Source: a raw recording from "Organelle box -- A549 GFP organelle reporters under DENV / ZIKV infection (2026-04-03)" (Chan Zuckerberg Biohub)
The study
Live A549 human lung adenocarcinoma cells, each well carrying one GFP-tagged organelle marker, were imaged in 3D every 6 h on a spinning-disk confocal. Wells were infected with Dengue virus, infected with Zika virus, or left uninfected (two wells). The collection allows organelles and cell shape to be compared across these conditions.

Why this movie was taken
It is one uninfected control field, from well B3, one of 17 control fields with this marker (wells A3 and B3); 9 Dengue and 9 Zika fields were also filmed. Left: GFP-tagged PNPLA2, a marker for lipid droplets, as a maximum projection that may not span the cells' whole depth. Right: label-free phase of the same field, one plane, reconstructed from brightfield. Scale 0.352 µm per pixel. Only 4 frames, at 0, 6, 12 and 18 h after the first, so cells can move, divide or detach unseen between them. Fluorescence is reduced in size and shown with gamma 0.7 and fixed contrast; the brightest parts can saturate. Bleaching, drift and focus are uncorrected. Fields of one well may overlap and are not independent replicates. The field was not chosen for what it shows and may be uneventful.

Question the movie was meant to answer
Without virus, what do the PNPLA2 signal and the cells' number, shape and position do over 18 h, if they change at all, as a baseline for the infected wells?

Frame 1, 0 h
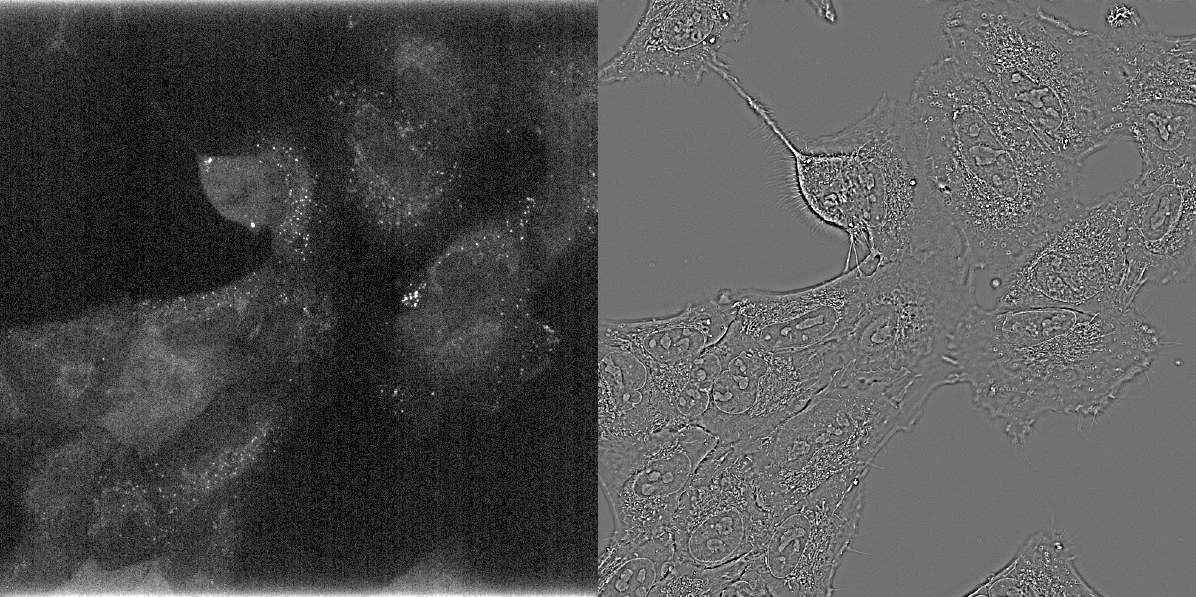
These A549 cells carry GFP on PNPLA2 (ATGL), the lipase that starts breakdown of stored triglyceride. In other cells, its delivery to lipid droplets depends on the secretory-pathway factors GBF1 and COPI [PMC3138737], and its co-activator ABHD5 and inhibitor G0S2 set how fast it releases fatty acids [PMC3198459] for membranes, signalling or mitochondrial oxidation. The GFP therefore reports where the lipase sits, not lipid content or lipase activity. Dengue and Zika are known to exploit droplets and their fatty acids [PMC7662613], so this uninfected field shows how much the marker and the cells vary without virus.

The cells are adherent and subconfluent, covering about two-thirds of the field in joined islands with free edges, and their clear nuclei and nucleoli suggest healthy interphase cells. PNPLA2 is partly diffuse through the cytoplasm and partly in small puncta. The puncta tend to coincide with optically dense granules, as lipase-coated droplets would, though no lipid dye confirms this. Puncta are numerous in some cells and sparse in others, with one tight cluster at a cell edge, so droplet load or reporter expression probably differs between neighbours. One compact cell, pressed against a flatter, puncta-rich one, has a taut, concave free edge fringed with fine fibres and a long tether to a neighbour, suggesting contraction or recent retraction. Its diffuse PNPLA2 is strong, but a flat cell in the left island is as bright, so reporter level probably matters as well as thickness.

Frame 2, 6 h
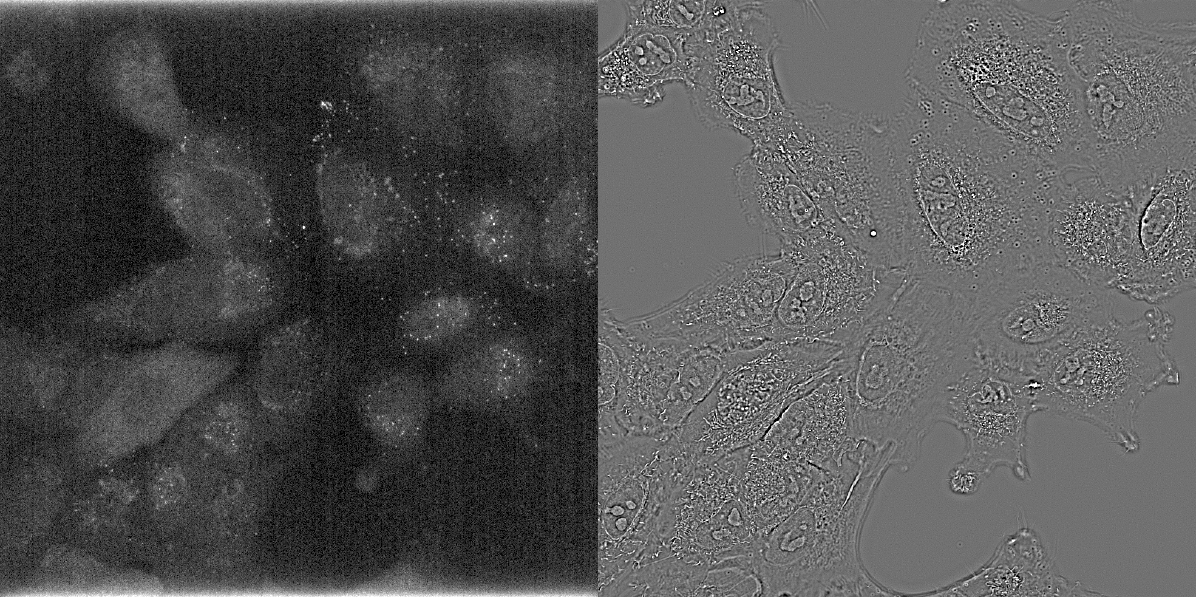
The cells are rearranging by crawling and re-spreading, and they now cover roughly three-quarters of the field. The taut cell has probably relaxed: its concave, fibre-fringed edge and long tether are gone, and flatter cells now bridge to the neighbour it was tethered to. Diffuse PNPLA2 there has fallen by about a quarter, but it has fallen as much in the flat neighbour and in a long, bright cell of the left island. Loss of height therefore need not explain it; bleaching or a shared fall in reporter level would fit better. At the lower margin, a cell edge now spans to a formerly separate cell in a smooth arc, as tension between distant adhesions would produce.

At the island's right edge, three smaller cells sit in the region where two broad cells lay. The lower two have a compact structure between them, possibly a midbody. Division is likely, though mitosis fell between frames and migration could contribute.

PNPLA2 puncta cluster near the nuclei of these smaller cells. Detectable puncta have dropped by about a third in the left half of the field but not in the right half, so dimming of the whole field cannot be the only cause. The earlier edge cluster is gone and another lies at the edge of the central cell, but puncta cannot be tracked across 6 h. Redistribution, droplet turnover and incomplete depth coverage all remain possible.

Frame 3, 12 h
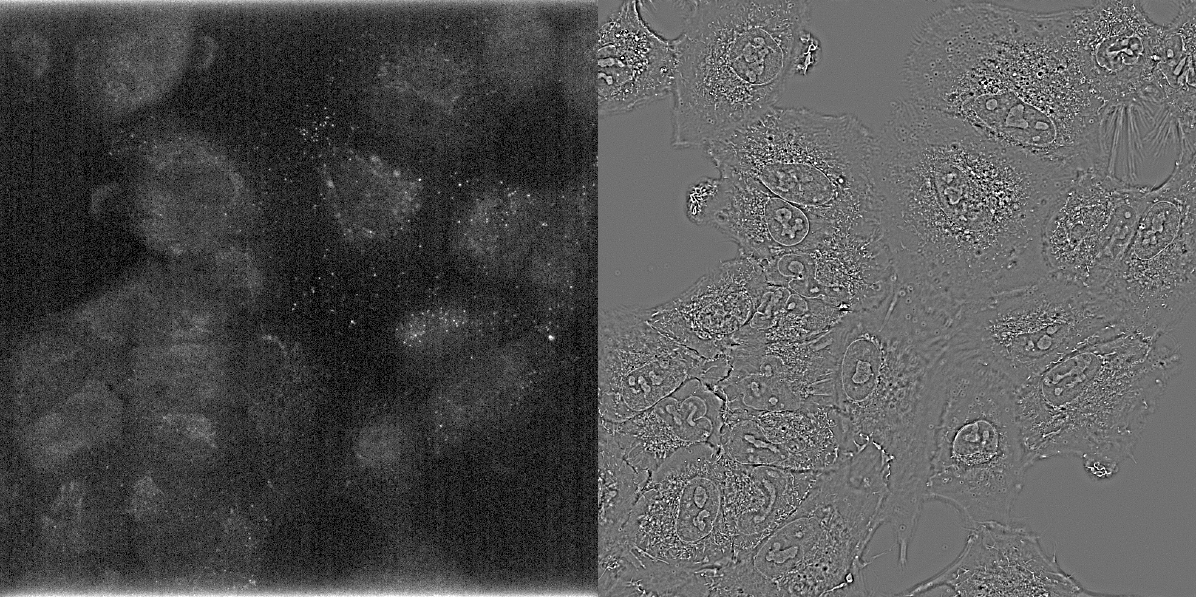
The cells keep re-spreading and exchanging free edges without any obvious overall loss. The lower cell of the possible sister pair has flattened into the bay, losing its narrow projections. The compact structure between the pair is gone; this fits completed division but does not prove it. The arc-shaped edge below has also been lost as the neighbouring flat sheet reorganised. At the upper right, cells have pulled apart, leaving fine, roughly parallel strands across a new gap, probably retraction fibres anchored at old adhesions. Gaps therefore both close and open.

In the left island, the long, diffusely bright cell is no longer recognisable and compact, closely packed cells occupy its place. Migration or division could explain this.

PNPLA2 puncta have thinned in several left-island cells and in the newly flattened cell, yet persist in the central cell and a right-hand neighbour. Local droplet turnover or lipase release is possible, but bleaching, focus and depth coverage could also dim puncta, so this does not establish increased lipolysis.

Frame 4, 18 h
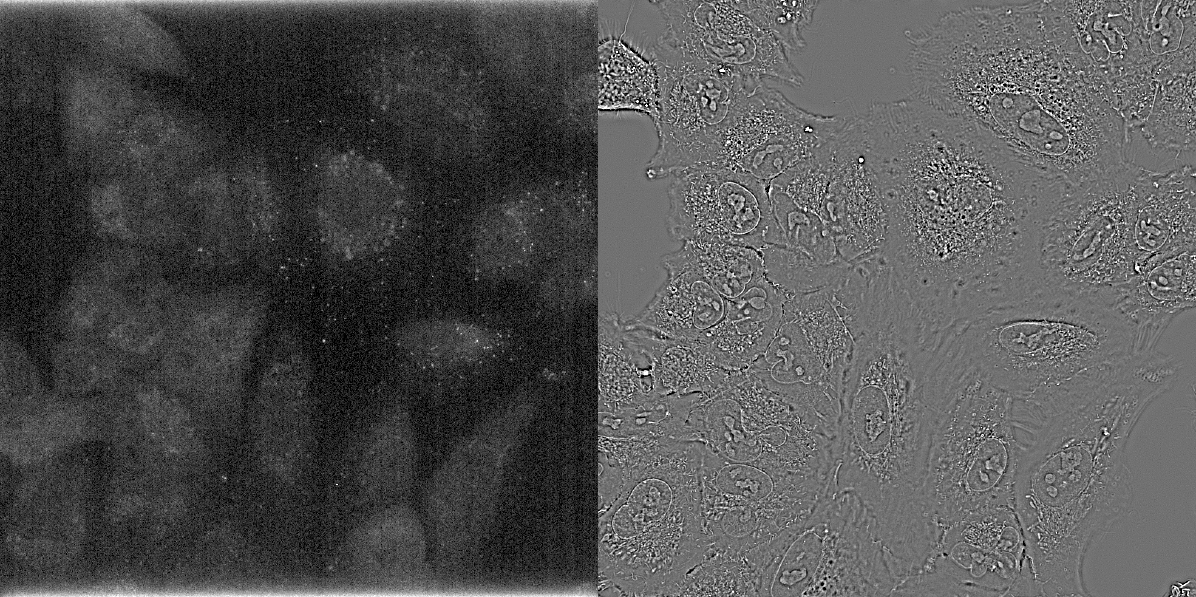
The cells are still moving and reshaping, and several are becoming polarised. At the lower right, a broad, flat cell has narrowed into a spindle with a long tail ending in fine fibres, probably a trailing edge still held by old adhesions; a few PNPLA2 puncta lie near the tail's end. The bay below has closed as its neighbours elongated and spread. More compact cells now occupy the upper left, where one broad cell lay; division or immigration could explain this. Farther down the left island, two compact, granular cells flank a small dense body at a narrow junction, possibly a midbody. The strands at the upper right are gone, fitting transient retraction fibres, although a smaller gap remains.

A cell at the left margin that was spread is now compact, with taut concave edges and a fringe of fine fibres. This is the same posture the tethered cell had at the start, so such contraction recurs without virus. Its diffuse PNPLA2 stays weak and does not rise, so compaction alone does not brighten the marker.

PNPLA2 puncta have now thinned across both halves of the field, including the right-hand cell that was rich in them, where the remainder sit mainly toward one end while its diffuse signal persists. In the central cell, PNPLA2 forms a rounder, granular perinuclear patch with fewer small puncta. Lipase redistribution or droplet turnover is possible, but so are focus and bleaching.

Across 18 h without virus, the cells remain adherent without obvious net loss and spread to cover nearly nine-tenths of the field, while shape, contacts and puncta vary widely. Such changes alone therefore cannot indicate infection.

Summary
PNPLA2 works on lipid droplets but is also found away from them. Its puncta here tend to coincide with optically dense granules, so they probably mark lipase-bearing droplets, not measured fat or lipolysis. At 0 h the A549 cells formed joined islands over about two-thirds of the field, with diffuse PNPLA2 and unevenly distributed puncta. By 6 h the taut, tethered cell was no longer recognisable, and flatter cells bridged its place. Three smaller cells occupied the region of two broad ones, so division is likely, but the possible midbody remains uncertain. At 12 h cells filled part of the lower bay while a fibre-crossed gap opened at the upper right. By 18 h the bay had filled, some cells were elongated, the left island was crowded with compact cells, and another cell had become taut and fibre-fringed. PNPLA2 puncta became sparser, first in the left half of the field and later in the right, but the central cell lost fewer than most. Cell crawling, adhesion turnover and probably division produced the rearrangement; the cause of puncta loss is unresolved.

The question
The movie answers this partly. Without virus, the cells stay attached, change shape and position in every interval, and spread from about 66% to 89% of the field. One other field of this well and one of the second uninfected well filled in likewise (60% to 86% and 71% to 98%). Identifiable nuclei rise from roughly 22 to 31 by eye, especially in the left island, but crowding makes the count approximate and division cannot be separated from immigration. Detectable PNPLA2 puncta fall from about 290 to 120, while diffuse signal falls by about a quarter. Dimming by that much would still have left about 180 of the original puncta detectable, and the left half lost most of its puncta (about 130 to 20) while the right lost about a third. Uniform bleaching therefore cannot explain all of it, but focus, depth coverage, reporter level and droplet turnover remain possible. Puncta also fell in those two uninfected fields, by about 30% and 45%, so a decline over 18 h is part of the uninfected baseline here. These few fields from two wells do not define a normal range and cannot show how infection differs.

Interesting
1. Puncta-rich cells may hold a distinct lipid state. A central cell, probably the same one, keeps about two-thirds of its puncta through 18 h while the field as a whole keeps about two-fifths. The remainder look coarser and more perinuclear. Confidence is low to moderate, because this is one cell. Track cells every 10–15 minutes with a neutral-lipid dye, full-depth stacks and an ABHD5 or G0S2 readout.

2. Many phase-dark granules lack PNPLA2. The large upper-right cell is rich in them at 12 and 18 h but has few puncta, and across the field puncta favour phase-bright granules, which share the contrast of dense nucleoli. The dark ones are therefore more likely watery endosomes, lysosomes or out-of-plane bodies than lipase-coated droplets. Lamellar bodies are less expected, since A549 cells form them mainly in long culture [PMC5085087]. Confidence is moderate for the mismatch and low for identity. Colocalise lipid dye, LAMP1 and ABCA3.

3. Small granular knobs sit at or near cell margins at 0, 6 and 12 h, and several at the later two times carry diffuse PNPLA2, suggesting they contain cytoplasm. They may be collapsed protrusions, blebs or dying fragments. Their presence is fairly certain, their identity is not. Use rapid imaging with membrane, actin and annexin V markers.

